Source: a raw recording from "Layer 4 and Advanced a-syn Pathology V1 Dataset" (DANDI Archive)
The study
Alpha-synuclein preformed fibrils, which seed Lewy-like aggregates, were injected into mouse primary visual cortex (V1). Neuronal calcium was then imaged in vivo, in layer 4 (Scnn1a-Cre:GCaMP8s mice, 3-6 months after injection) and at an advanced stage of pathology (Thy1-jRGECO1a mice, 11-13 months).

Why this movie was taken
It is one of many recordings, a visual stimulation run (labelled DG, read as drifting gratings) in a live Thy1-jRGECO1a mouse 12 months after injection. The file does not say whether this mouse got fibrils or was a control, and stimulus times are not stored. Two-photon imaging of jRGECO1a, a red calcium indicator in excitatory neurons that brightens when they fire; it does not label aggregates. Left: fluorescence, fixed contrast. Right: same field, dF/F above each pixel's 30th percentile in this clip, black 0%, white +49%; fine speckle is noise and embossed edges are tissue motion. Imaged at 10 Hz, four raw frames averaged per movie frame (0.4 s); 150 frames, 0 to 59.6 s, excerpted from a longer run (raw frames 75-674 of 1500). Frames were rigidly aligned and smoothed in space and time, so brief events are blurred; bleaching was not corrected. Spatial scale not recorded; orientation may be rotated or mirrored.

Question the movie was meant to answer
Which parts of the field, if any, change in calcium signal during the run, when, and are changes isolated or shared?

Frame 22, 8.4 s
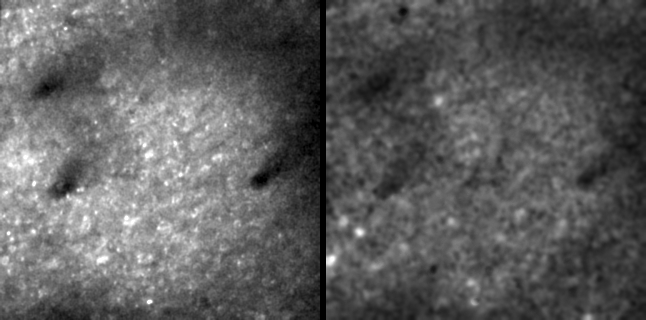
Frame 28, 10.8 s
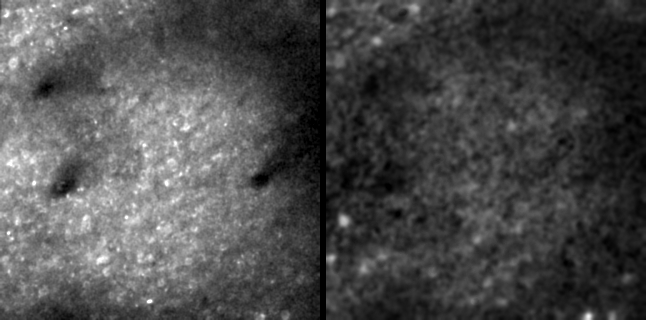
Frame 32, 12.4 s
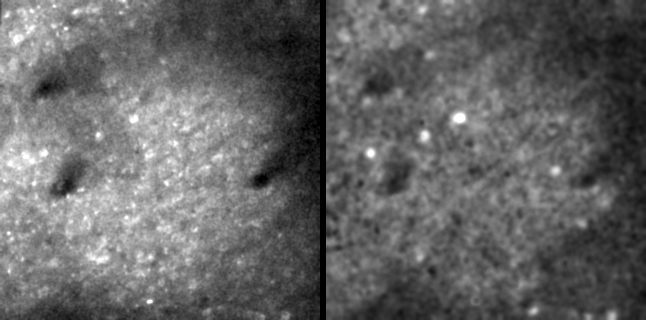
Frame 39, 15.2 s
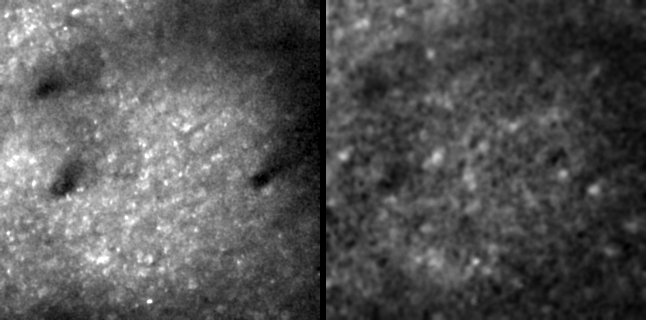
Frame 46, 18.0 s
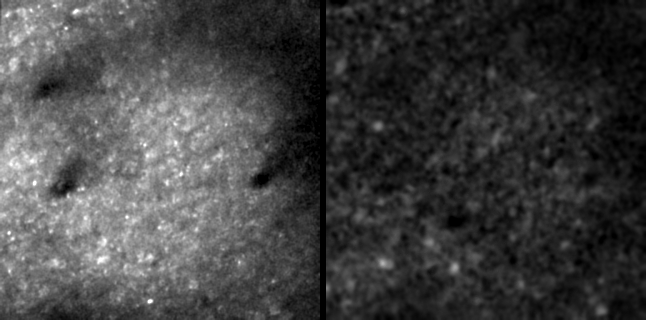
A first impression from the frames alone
A cell locked to a 4 s clock that fires on runs of cycles and then skips many. Seen: all noted peaks share one phase of a 4 s cycle. The cell fires on four cycles in a row (17.2-29.2 s), yet is weak or silent near 13.2 and 33.2 s and on most cycles after 37.2 s. Established: V1 cells can respond to grating onset, offset or temporal phase, with large trial-to-trial variability. Inference: four successive responses are awkward for a narrowly tuned cell if every cycle brings a new orientation. The 4 s period may instead be an on/off or slow drift cycle, with response probability set by state, adaptation or orientation. The precise timing with unreliable occurrence is the unusual part, and it could be compared between fibril and control mice.

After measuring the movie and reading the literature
A V1 cell answers most 4-second cycles
One brain cell in the mouse visual area clearly brightens on 12 of 15 ticks of a 4-second cycle that many other cells in the field also follow, so its apparent long silence late in the clip is weaker responses hidden by a fading display, although up to three ticks may be real misses.

What the claim still lacks comes first. There is no stimulus log, running or pupil record, treatment label or full run, so cause cannot be tested. One test went against a stimulus clock: the 4 s phase did not line up with run start across movies.

The first reader saw a lower-left cell that fires on a 4 s clock and then skips many cycles. The clock is real. The cell is a compact soma that brightens in place, with a best period of 4.00 s. Of 15 expected times, 12 show a clear response. Three do not: 1.2 s has no peak, and 13.2 and 33.2 s have small bumps within the noise; 53.2 s is modest (z 2.5 by the stricter test). My first draft overstated these weak cycles by comparing maxima with single frames; the fairer test is a check.

The long silence after 37 s is not there. All five later cycles respond (z 3.6-9.8), and undivided brightness rises on 14 of 14 testable cycles, beyond 95% of random places each time. The field fades by about 20%, so the fixed-baseline dF/F panel darkens from a mean of 16.5% to 0.3%. Display processing thus produced the apparent silence. Strong cycles do not come in runs (p=0.79).

Could processing have made the clock? Averaging four raw frames and smoothing in time blur each response and limit timing to about 0.4 s. They do not create a 4 s period, and frame shifts carry little power at 4 s. Excerpting cuts the first cycle and limits amplitude tests to 14 cycles.

The timing is shared: 62 of 150 bright sites follow 4 s here, and the period is best in 4 of 5 other movies, but only 1 of 150 sites follows it in the fifth. Sites form two groups half a cycle apart, and an adjacent cell is active in the opposite half. I infer a repeating visual stimulus. The cell is steadier than most peers: it exceeds its off-phase range on 93% of cycles, against a median of 40%. So it is among the more reliable cells, the reverse of an unreliable one.

A 20 s amplitude pattern (r=0.87, p=0.02 over eight lags) fails with undivided brightness (p=0.197) and does not reach significance elsewhere. Response variability in mouse V1 is well described, nearest in PMC11575896. The record does not discuss this cell, and no source paper was found. Nothing bears on alpha-synuclein.

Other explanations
1) True occasional misses, up to 3 of 15 cycles (1.2, 13.2, 33.2 s): about 35%, compatible with the main explanation. For: z 1.1-2.0 against a fair null. Against: local peaks at 13.2 and 33.2 s, and undivided brightness rises 21% and 10% there, which may include surround signal; 1.2 s sits on an earlier event's decay. Long skips after 37 s: about 2%.
2) Amplitude set by a 5-cycle (20 s) stimulus order: about 20%. For: lag-5 r=0.87, p=0.02 over 8 lags. Against: 9 overlapping pairs, post hoc; with undivided rises r=0.66 and p=0.197 over 8 lags; population lag 5 is 0.02, p about 0.02 uncorrected for 10 lags, and it does not reach p<0.05 in the other 4 movies with enough locked sites.
3) State or shared gain sets amplitude: about 30%, untested directly. Correlation with 36 in-phase sites' mean is 0.31, individual -0.59 to 0.77.
4) Motion, focus or neuropil artefact: about 2%. Shift SD 0.16/0.08 px with little 4 s power; the adjacent cell is anti-phase. The annulus does carry a 4 s component (R=0.28) and includes that neighbour, so division may distort amplitudes. Focus was not tracked separately.
5) Internal 4 s rhythm or another fixed rig cycle: about 5%; same period in three mice makes the first unlikely, the second is not excluded.

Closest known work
Nearest opened: PMC11575896 (passages). Same: mouse V1 responses vary from trial to trial, part of it through shared gain linked to running. Differs: population model with behaviour recorded; here one cell and no behaviour.
PMC7092962 (passages). Same: two-photon grating responses in mouse V1, response size tens of percent or less; its abstract says studies report about half of cells responsive. Differs: depth study with known stimuli.
PMC9981605 (passages). Same: history and expectation change grating response gain. Differs: known orientation sequences.
PMC8643497 (passages). Same: fibril-seeded mouse with in vivo cortical imaging. Differs: striatal seeding; passages read show no V1 grating test.
PMC5519560: abstract opening only, not opened.
Left as new: only the unproved 20 s amplitude pattern in one cell.

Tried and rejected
Claim of my first draft that no cycle is clearly empty: narrowed to 12 of 15 clear after a fair maximum-of-3 null and inclusion of the 1.2 s cycle. Claim that amplitude variation is unusually low (5th lowest of 62): dropped as evidence, because strongly locked sites have low variation by selection. Runs test: p=0.79. Population orientation repeat at cycle lags 1-12: all means negative, lag 5 -0.009. Locked-site lag tests in other movies: several lags nominally below 0.05, uncorrected. Half-cycle control gave z -1.3 to 1.0, but measuring 0.8 s early still gave up to 6.7, as expected on a rising flank. Run-start phase alignment and same-cell matching: failed. Locked sites were not segmented as cells; some may be processes or neighbours of one another.

